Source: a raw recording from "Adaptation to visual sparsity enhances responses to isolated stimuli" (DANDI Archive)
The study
The authors use two-photon microscopy to image genetically targeted neurons of the motion-vision pathways in the optic lobe of living, head-fixed Drosophila viewing light and dark patterns. They ask whether and how responses depend on stimulus sparsity, that is, whether contrast changes are rare and isolated or dense.

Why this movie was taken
It is one of many recordings covering several cell types; nobody chose it for what it shows, and it may be uneventful. Here Mi1 neurons, medulla cells of the ON (brightening) pathway, express GCaMP6f (brighter = more calcium; listed genotype +;UASGC6f;R19F01) in a female, 2-7 days old. One optical plane. Top: fluorescence. Bottom: difference from each pixel's median in this clip (grey none, white brighter, black dimmer). This is the first minute (0-59.69 s) of a 15 min recording: 195 frames, each averaging 4 raw frames, timed at the stated 13 frames/s (the file also carries a conflicting rate of 3). Background was subtracted and images smoothed; bleaching was not corrected. Speckle is photon noise; paired black and white edges may be tissue motion; faint stripes are stray stimulus light. Stimulus identity and times, scale and orientation are not recorded.

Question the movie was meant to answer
Does calcium in Mi1 neurons change during visual stimulation, and if so where, when and in which direction?

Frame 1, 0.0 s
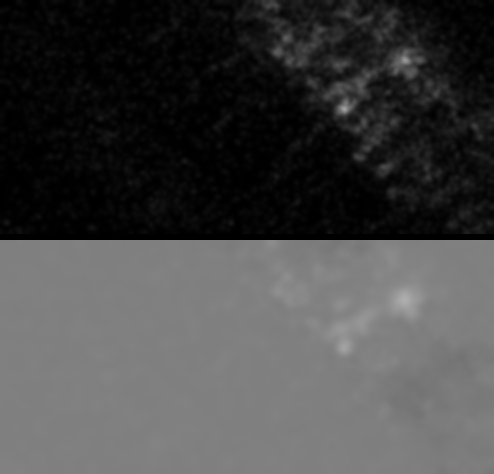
Mi1 neurons repeat once per visual column across the medulla, so a row of them forms a map of visual space. In other work, each Mi1 cell receives glutamatergic input from the lamina cell L1. Brightening hyperpolarizes L1, its glutamate release falls, and Mi1 depolarizes and takes up calcium. The glutamate-gated chloride channel GluClα is needed in the circuit for this ON response, but single cell types below L1 keep responding without it, and GABA acting through Rdl contributes, so release from L1 inhibition is only part of the mechanism [PMC6845231]. Mi1 then passes the ON signal, probably through acetylcholine [PMC5435463], to T4, where direction selectivity arises. Its arbors lie mainly in layers M1, M5 and M9-10, linked by a thin neurite. The recording asks how GCaMP6f in these processes follows light and dark patterns, and the wider study asks whether sparse or dense contrast changes matter.

At the start, Mi1 processes fill an oblique band of neuropil, while the rest of the plane is almost unlabelled. Calcium is already uneven: two spots on opposite sides of the band, with a fainter strand between them, all sit above their clip median, while neighbouring neuropil further along the band is slightly below. The aligned spots and strand are probably arbors in different layers of one column, or a few adjacent ones, perhaps caught during or just after an ON response. Without the stimulus record, spontaneous activity is equally possible, and one frame cannot show whether calcium is rising or falling.

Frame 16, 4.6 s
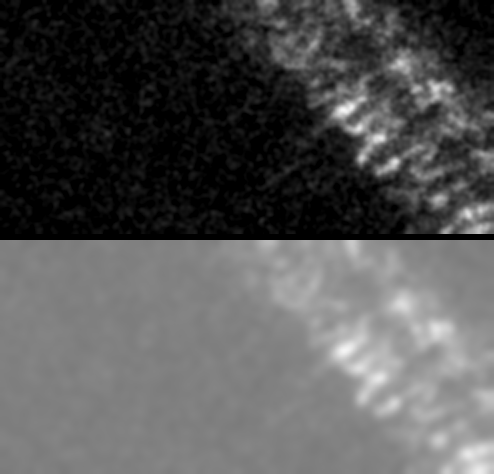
Mi1 calcium first rises in separate groups of columns, then falls across the map, then surges almost everywhere at once. By 0.6 s the opening column has lost its lead, and other arbors on both sides of the band have brightened. They fade by 1.5 s, and by 3.7 s much of the band is below its median. Calcium is at its lowest at 4.0 s, then rises in both layers together by 4.3 s and reaches its highest level so far at 4.6 s.

The patchy phase fits local brightening at different points in visual space, and the decline fits darkening or decay after a transient response. Speckle outside the neuropil stays low throughout, then jumps at 4.0 s, while the arbors are still at their dimmest. Light from a brighter screen therefore probably precedes the calcium by up to about 0.3 s, and columns along the whole map then start almost together. This order fits widespread brightening that silences many L1 terminals and disinhibits their Mi1 partners. The diffuse light itself cannot explain the sharp, arbor-shaped rise, and a change in the fly's state alone is less likely.

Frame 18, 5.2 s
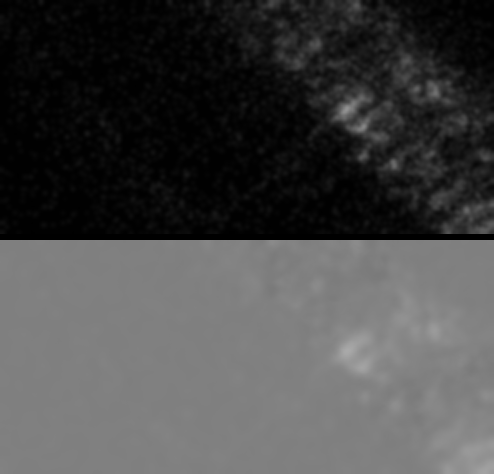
Mi1 calcium is now being cleared across most of the map, so the surge was a transient lasting roughly a second. Arbors in both layers have lost about a third of their signal by 4.9 s, and most are close to their clip median by 5.2 s. Speckle outside the neuropil is still strong at 4.9 s and drops only by 5.2 s, so the decline begins while the screen is probably still lit. The Mi1 ON response is therefore partly transient. In other work it falls from a peak to a plateau during full-field flashes, and GABAergic feedback from C2 limits its size and sharpens its timing [PMC13211874]. After the light drops, renewed glutamate from L1 probably completes the fall, while pumps, buffers and GCaMP6f's own decay smooth it.

The recovery is uneven. One or two neighbouring columns keep raised calcium in their arbors along one edge of the band, with a weaker remnant across the band and another group at the far end. Nearby arbors that were almost as bright at the peak have nearly returned to median, so a uniform decay from different heights fits poorly. Those columns may still view a brighter patch, or their cells may recover more slowly.

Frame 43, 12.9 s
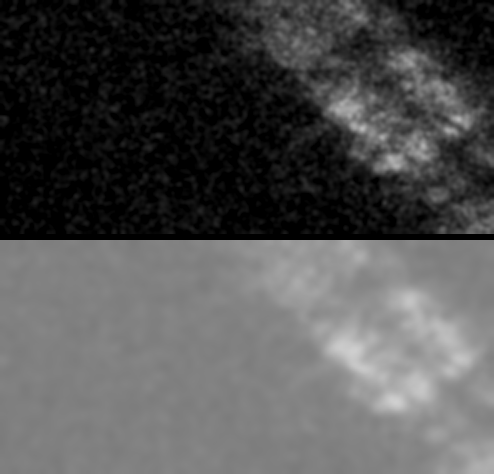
Mi1 neurons repeat the map-wide calcium rise four times, at about 6.6, 8.6, 10.8 and 12.6 s, so the first surge belongs to a regular rhythm with a period near 2 s. Arbors in both layers brighten together each time, with similar column-by-column texture, and fall to or below median between surges (8.0, 9.8, 12.0 s). Speckle outside the neuropil steps up just before each rise, to much the same level, and stays high for about a second. Repeated full-field brightening, relayed through L1, is the likeliest drive; shared state changes would hardly follow a light signal so regularly.

By 12.9 s, just past the latest peak, a block of neighbouring columns has the strongest calcium in both layers, while arbors toward both ends are weaker. Those weaker columns also responded at 12.6 s, and the speckle is as strong as in the earlier flashes. The unevenness therefore looks more like unequal response size among columns than a bright patch in a limited part of visual space. Blurred, shifted texture means movement or a focus change could contribute.

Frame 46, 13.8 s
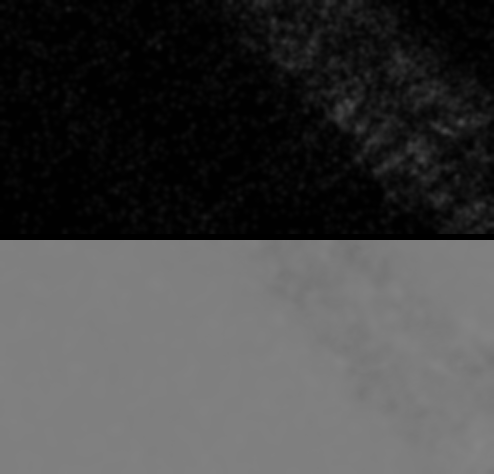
Mi1 neurons end this response as quickly as the earlier map-wide surges, with calcium falling in both layers together. By 13.2 s arbors have lost almost half of their 12.6 s signal, while the central block remains the most clearly raised. Only a faint excess is left there at 13.5 s, and by 13.8 s much of the band lies slightly below median. The block's later return may simply reflect its higher starting level.

Speckle outside the neuropil fades partway through the scan at 13.2 s and is low by 13.5 s, so the main fall coincides with a probably darker screen, when L1 terminals should resume inhibiting Mi1. Calcium clearance and GCaMP6f's own decay limit how fast the drop can appear. Being below median need not mean calcium is below true rest, because the median includes active periods. Several dim arbors reappear at 13.8 s close to where they were at 12.9 s, so lasting tissue displacement is an unlikely cause of the loss.

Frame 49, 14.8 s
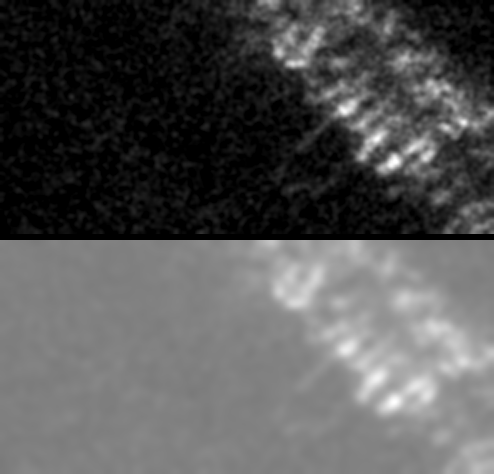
Mi1 neurons start another map-wide calcium rise after a brief low, about 2 s after the last, keeping the rhythm. Arbors are at their dimmest at 14.2 s, climb in both layers by 14.5 s, and by 14.8 s show some of the strongest signals so far. The rise takes about 0.6 s and probably reflects widespread brightening that again relieves Mi1 of L1 inhibition. Speckle outside the neuropil has already about doubled at 14.2 s, before the arbors rise, which fits light arriving first, then transmission and GCaMP6f's slow onset.

The columns respond unequally: a central group is strongest, while those toward the ends start at the same time but respond less.

By 14.8 s, a thin neurite extends out of the band from a bright arbor. Mi1 is confined to the medulla apart from its cell body and the fibre leading to it, so this is probably a cell body fibre. If so, that edge faces the distal medulla and the calcium rise reaches beyond the synaptic arbors.

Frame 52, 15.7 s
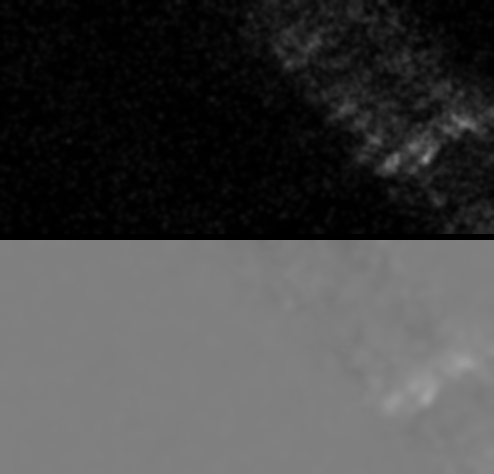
Mi1 neurons now lose calcium column by column, so the map-wide response shrinks to a small group of columns before it ends. Columns toward both ends dim first, by 15.1 s, while the central arbors stay close to their peak. A neighbouring column follows by 15.4 s, and by 15.7 s only about two adjacent columns remain modestly above median, with most others near it.

The surviving columns keep about four fifths of their peak at 15.1 s, when most others keep half to two thirds, and fall more steeply afterwards. Speckle outside the neuropil is still at full strength at 15.1 s, so the loss elsewhere starts under a lit screen and probably reflects a transient ON response. The speckle then drops throughout the image by about 15.4 s, before the surviving columns fade. Their delay could mean slower adaptation or clearance in those cells, or a locally brighter scene that diffuse stray light cannot reveal. Their arbors persist on both sides of the band, as expected if one cell's response reaches both layers.

The putative cell body fibre also fades from view, supporting an activity-linked calcium signal there.

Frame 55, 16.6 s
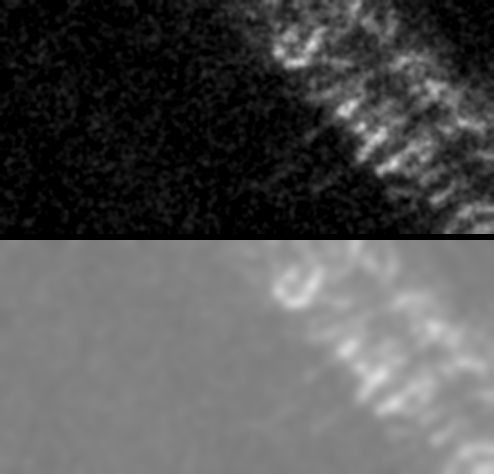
Mi1 neurons begin another map-wide ON response about 2 s after the last, and light again arrives first. The last active columns lose their remaining calcium by 16.0 s, leaving much of the band slightly below median. At 16.3 s, speckle outside the neuropil steps up partway through the image, as expected if the screen brightened during a scan, yet most arbors are still dim. By 16.6 s, arbors in both layers have risen sharply together.

This order, within about 0.3 s, fits brightening that hyperpolarizes L1, cuts its glutamate release and disinhibits Mi1, and makes a purely internal state change less likely. The diffuse stray light cannot produce the arbor-shaped increase itself.

Columns silent at 15.7 s now respond as strongly as those that stayed active longest, so their earlier dimming was not a lasting loss of responsiveness. Faint neurites reappear beyond the same edge of the band, supporting calcium entry into, or spread along, probable cell body fibres.

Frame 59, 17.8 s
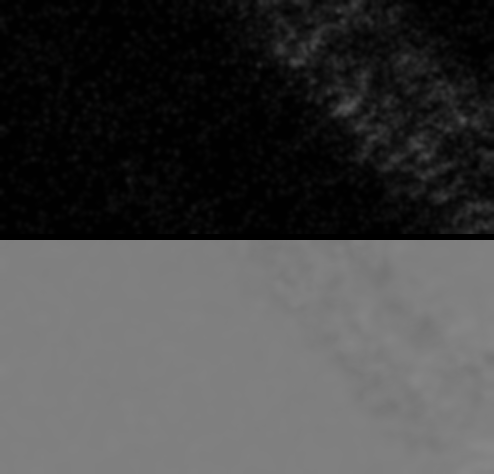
Mi1 neurons hold the map-wide calcium rise for about 0.3 s, then lose it nearly in unison. Arbors in both layers stay strong at 16.9 s, where smeared texture suggests slight movement, then fall by 17.2 s. Little excess remains at 17.5 s, and much of the band is just below median by 17.8 s. This is the seventh surge in the regular series.

Speckle outside the neuropil drops at 17.2 s, with a faint step across the image, as if the screen darkened during a scan. Darkening would depolarize L1, restore its glutamate release and inhibit Mi1 across the map. The step falls within an averaged frame, so the exact order of light loss and calcium decline is unresolved.

Unlike the staggered ending at 15.7 s, no group of columns clearly outlasts the others, although the loss of stray light looks equally uniform both times. The difference may therefore lie in the cells' recent history rather than the screen. One arbor is still brightest at 17.2 s, and a thin neurite leaves the band there, strengthening the cell body fibre interpretation; both then fade.

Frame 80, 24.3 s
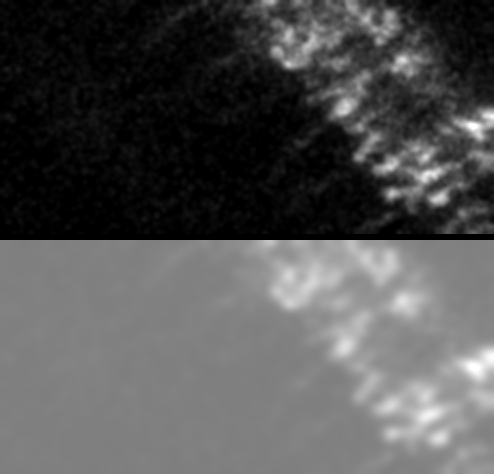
Mi1 neurons go through their longest low-calcium period so far, then respond from one end of the map onward. Calcium keeps falling after 17.8 s, so that frame was not yet the floor, and arbors in both layers stay flat at that floor from about 19 to 23 s. Weak speckle outside the neuropil suggests a steadily dark screen, with L1 probably keeping Mi1 inhibited.

At 23.4-23.7 s, columns at one end brighten in both layers while the rest stay below median. By 24.0 s the rise has spread inward, a separate group toward the opposite end has also begun, and by 24.3 s all but that far margin is strongly active. Speckle rises only slightly and gradually, unlike its sharp steps before the earlier surges. A bright edge entering the fly's view fits this better than a full-field flash, although two local bright patches are also possible.

Signal concentrates in arbors along both sides of the band, while neuropil between them stays dimmer, as expected for Mi1's layered branching. Several thin neurites now leave the same edge at intervals, strengthening the case for cell body fibres from different columns.

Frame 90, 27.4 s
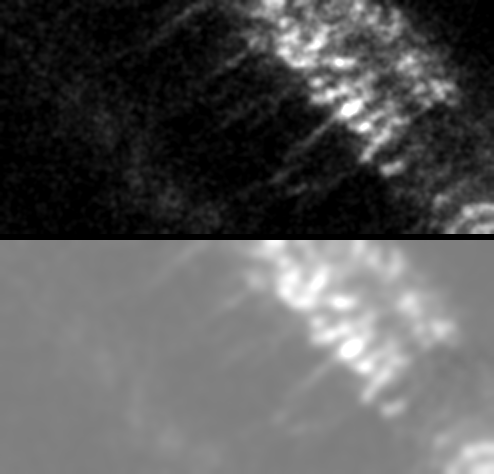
Mi1 neurons turn a shared ON response into a divided map with a sharp border. Arbors in both layers strengthen until about 25 s and stay high through 25.8 s, so this response outlasts the earlier map-wide surges. By 26.5 s, columns in the middle and toward one end are losing calcium, while a block at the other end and a small group at the far margin stay raised.

Between 26.8 and 27.4 s, columns next to the surviving block switch back on strongly, while those beyond dim further, so border and gap both move toward the far margin. The border crosses both layers along the column axis, as expected if each cell reports its own point in space. A bright edge moving through the scene probably disinhibits these columns while L1 inhibits their neighbours.

Neurites are clearest beside reactivated arbors. Faint patches beyond them, visible from about 24.6 s, brighten abruptly at 26.8-27.1 s and are probably Mi1 cell bodies. Those nearest the leading end peak first, and all of them before the arbors do, so a slow somatic rise does not explain them; they may belong to columns at or beyond the leading end, which the front reaches earliest.

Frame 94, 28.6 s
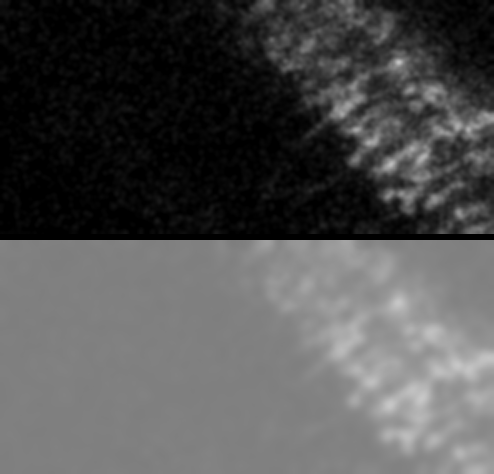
Mi1 neurons close the gap in their map, then lose calcium, with the columns that came on first fading first. The dim columns beyond the 27.4 s border brighten in both layers by 27.7 s, and by 28.0 s hold some of the strongest arbors. Their rapid recovery shows they were inhibited or unstimulated, not unresponsive.

This handover favours brightening that spread across neighbouring points in visual space, silencing L1 inputs in turn. Because the gap also fills beside the far group, a second bright patch or a uniform step remains possible. By 28.0 s the earlier-active end is already fading; by 28.6 s the whole band has dimmed but remains above median, most clearly in the recently recruited columns. Renewed L1 inhibition or adaptation could produce this order.

The presumed cell bodies fade before most arbors do, those nearest the earlier-active end first, and little is left by 28.0 s. That order repeats the one in which they brightened, as expected for somata of columns the front reached early. A single focus shift would be less likely to dim them in sequence.

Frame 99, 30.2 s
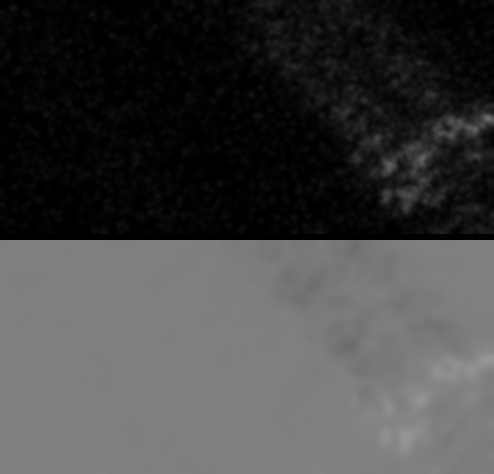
Mi1 neurons narrow the map-wide response to one block of adjacent columns, excite that block again, and then let it fade. By 28.9 s calcium is falling toward the end that responded earlier, though smeared texture suggests brief movement. By 29.2 s arbors in the block stand well above their sharp 28.6 s level on both sides of the band, while most other columns are near median. That rise means renewed excitation, not just slow clearance or sharper focus.

A bright patch covering a limited part of visual space probably keeps these columns' L1 inputs silent while L1 inhibits the neighbours. Because the block lies among or near the recently recruited columns, the spreading-brightness idea remains possible, but a new patch fits too. Surround inhibition, known for Mi1 from other work, could sharpen the border.

The block stays strong at 29.5 s, then loses most of its excess by 30.2 s, while the silent columns sink below median. Darkening or adaptation could end the response.

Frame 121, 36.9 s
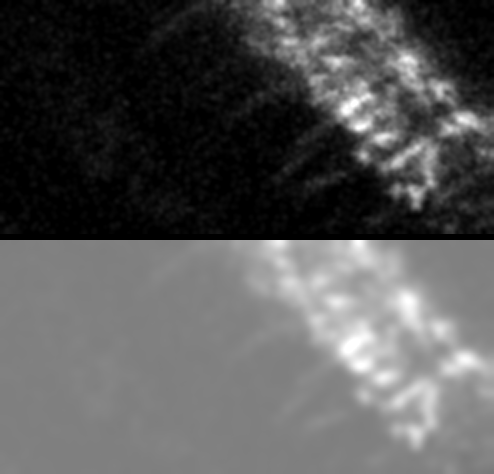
Mi1 neurons lose their last patch of raised calcium, stay quiet for over three seconds, then respond again from one end of the map. The block still active at 30.2 s is at or below median by 31.4 s, and arbors in both layers stay low through 34.2 s. A steadily dark scene probably keeps L1 releasing glutamate onto Mi1.

From about 34.8 s, columns at the end opposite that block brighten slowly, and by 35.7 s they stand out in both layers while the rest remain below median. By 36.3 s the rise has reached the middle of the map, and by 36.9 s all but the far margin is strongly active. The same end led at 23.7 s and after 26.5 s, so a bright edge crossing visual space in the same direction fits, although a local patch followed by wider brightening could look similar. Speckle outside the neuropil rises only gradually, which also suits a moving edge. A strong response after another long low repeats the 24.3 s pattern, supporting either recovery from adaptation or a large light step.

Several cell body fibres reappear, with faint patches beyond them, so the presumed somata again show calcium alongside strong arbor activity.

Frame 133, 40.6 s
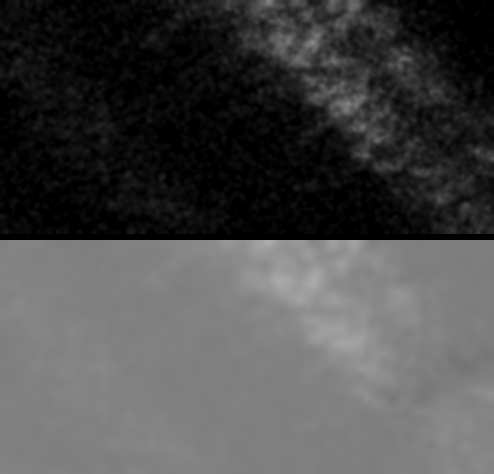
Mi1 neurons complete the sweep across the map, partly lose calcium, then fire a second wave that travels back the other way. Columns at the far margin join strongly by 37.5 s. At 38.8 s most arbors have dropped in both layers, but those late-joining columns have climbed to their strongest level. The rise then runs through the middle at about 39.4 s and reaches the end that led first at 39.7-40.0 s, while the far margin is already fading. This rebound needs fresh excitation, probably brightening that moves back across visual space and silences L1 inputs in reverse order. Because the direction has changed, fixed delays among columns cannot explain the order.

The shutdown follows the same path: by 40.0 s the late-joining end has lost most of its calcium while the middle and opposite end stay raised, and by 40.6 s only a modest excess remains there.

At 39.4 s a clear cell body fibre leaves the brightest arbor, yet the presumed somata are faint. They brighten from 39.7 to 40.3 s, in sequence and in the direction of the wave, as expected if they belong to columns the wave reaches last; a somatic delay is also possible. Movement into the plane would be less likely to light them in order.

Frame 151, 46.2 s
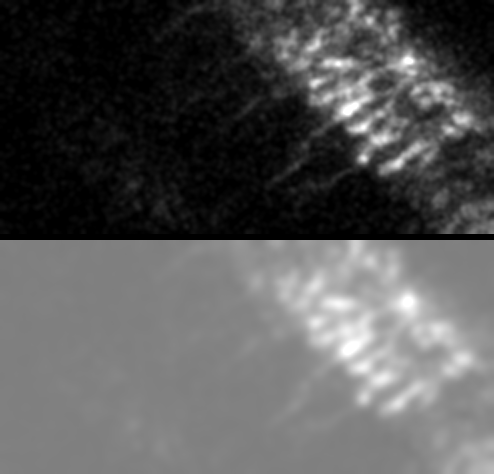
Mi1 neurons divide the map again, go quiet together, then mount another strong but incomplete ON response. By 41.5 s, calcium has jumped in columns that had faded early, while the rest sink below median. This reversal needs new excitation. The border crosses both layers along the column axis, and a faint fibre leaves the active block, linking these fibres to columns that are responding.

Within the block, columns away from the border peak first, at 41.2 s, and dim first; those near it peak by 41.8 s and hold longest. Only a trace remains at 43.4 s, and the whole band is low at 44.3 and 45.2 s. A bright patch drifting a short way toward the middle of the map before disappearing could silence L1 inputs in this order, although uneven adaptation also fits.

At 45.8 s a new rise starts in a few columns of this region, and by 46.2 s it has spread toward the end that led at 35.7 s, with intensely bright arbors and several cell body fibres. Speckle outside the neuropil hardly changes at 45.8 s, arguing for local rather than full-field brightening. A group of columns that responded at 41.5 s stays dim between active neighbours, probably viewing a darker strip or lagging behind. Simple recovery from adaptation would not by itself create that gap.

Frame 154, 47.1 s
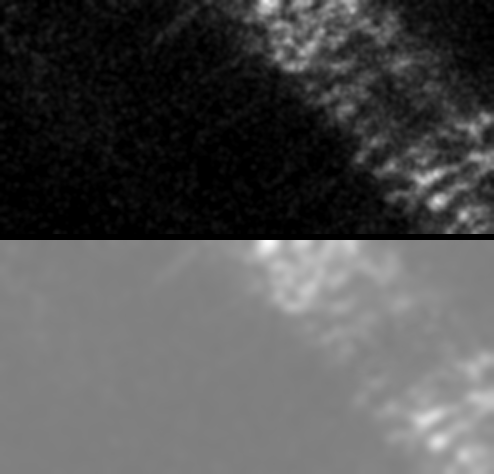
Mi1 calcium moves along the map as a travelling gap, with columns ahead of it switching off and columns behind it switching on. The dim group at 46.2 s starts filling by 46.5 s, beginning beside the active far margin, and is strong by 47.1 s. Meanwhile the neighbouring block loses calcium from the gap-facing side onward, in both layers. By 47.1 s the middle of the band has lost most of its calcium, while the opposite end, which peaked around 46.5-46.8 s, fades more slowly. The gap travels in the opposite direction to the sweep at 35.7-36.9 s.

A dark strip sweeping across visual space would restore L1 inhibition ahead of it and release Mi1 behind it. This fits the ordered shift better than the lagging-columns idea at 46.2 s, although separate patches changing in sequence could look similar.

Cell body fibres fade beside the dimming block and strengthen briefly toward the opposite end. The faint presumed somata shift the same way, peaking from about 46.2 to 46.8 s in that order, which favours activity-linked calcium over a focus change.

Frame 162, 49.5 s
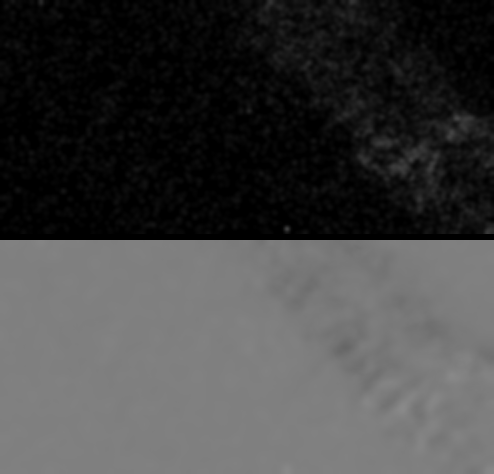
Mi1 calcium stops travelling and settles in a few neighbouring columns before the whole map goes quiet. By 47.4 s the active block has extended a little toward the middle, lighting arbors in both layers up to a sharp border along the column axis. Columns behind it, at the far margin, have largely dimmed by 48.0 s, while those at the opposite end fade more gradually.

The border then stays put through 48.6 s, and the middle columns show only a weak excess. A dark strip sweeping steadily should have released them next, so that idea from 47.1 s now needs a stop or a change of scene; a limited bright patch that shifted and then held fits better. Surround inhibition could help keep the border sharp.

A cell body fibre beside the block is visible from 47.4 s and fades as its arbors do. The arbors weaken after 48.3 s and drop steeply by 49.2 s, leaving only a trace in the block at 49.5 s, as L1 inhibition probably returns. The fine paired edges then suggest slight movement.

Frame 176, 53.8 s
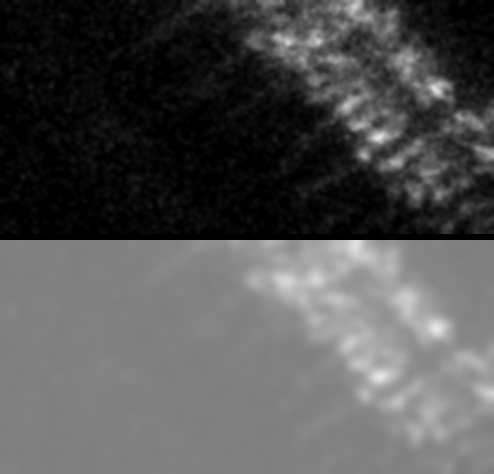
Mi1 neurons clear the last calcium from the block that held out at 49.5 s, stay quiet for over two seconds, then respond from the opposite end of the map. Arbors in both layers are below median from 50.2 to 52.9 s, with little speckle outside the neuropil for most of that time, so a dark screen probably keeps L1 inhibiting them.

At 53.2 s, speckle has risen slightly, but only columns at that end have clearly brightened, in both layers. Most of the rest are still near or below median. By 53.8 s, strong calcium fills most of the map, including the block that was active last, while columns at the far margin remain weak. This one-ended start after a long low resembles 35.7-36.9 s. A bright edge sweeping across visual space could silence L1 inputs in that order, though local brightening followed by wider brightening, or unequal response delays, also fits.

Several thin cell body fibres reappear at 53.8 s, with very faint patches beyond them, again alongside strong arbor activity.

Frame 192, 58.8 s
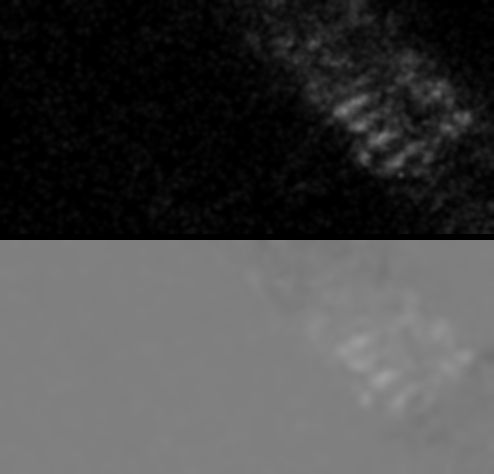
Mi1 neurons complete the map-wide ON response, lose most of it, then fire a second wave whose leading border advances along the map. Columns at the far margin join strongly by 54.8 s, completing a one-ended sweep. Calcium stays high at 55.4 s and drops in both layers by 56.3 s, leaving the largest excess at the far margin and smaller ones toward the leading end.

From 56.6 s the leading end brightens again, and by 57.2 s its columns are intensely active up to a sharp border. By 57.8 s that border has recruited neighbouring columns in both layers, while the earliest ones fade. The wave stops short of the far margin, which keeps dimming, and by 58.8 s only the later-recruited block holds a modest excess. A bright edge or patch moving across visual space, silencing L1 inputs in turn, probably drives this; the later fade fits darkening or adaptation.

A clear cell body fibre leaves the active block near the border at 57.2 s. Faint presumed somata brighten in sequence with the wave from 56.6 to 57.2 s, then fade by 57.8 s, favouring activity-linked calcium over focus drift.

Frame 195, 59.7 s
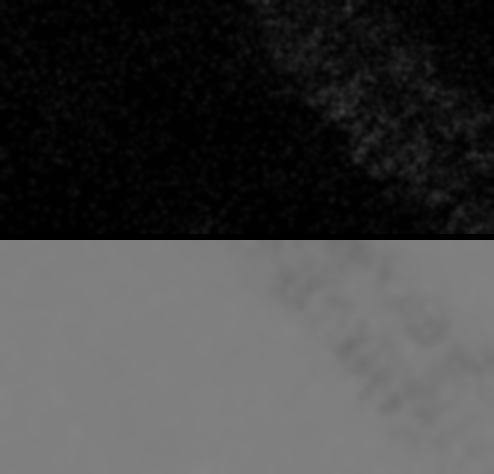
Mi1 neurons clear the calcium left by the second wave, and the clip ends with the whole map quiet. The last active block loses most of its excess by 59.1 s, in both layers, leaving only a trace. By 59.4 s its arbors are slightly below median, and by 59.7 s the dip extends along both sides of the band. Unlike the reactivated block at 29.2 s, these columns show no fresh rise. A fast drop followed by a slower tail fits renewed L1 inhibition, with calcium extrusion and GCaMP6f's own decay shaping the tail. The dips are deepest at arbors that were active at 58.8 s, probably because their frequent responses raise their median.

Over this minute, Mi1 calcium rises repeatedly, first in seven regular map-wide surges that follow probable screen light, later in blocks or moving fronts, then falls toward a low floor. That fits retinotopic ON signalling. Without stimulus times, the movie cannot confirm the patterns behind the moving fronts or test the effect of sparsity.

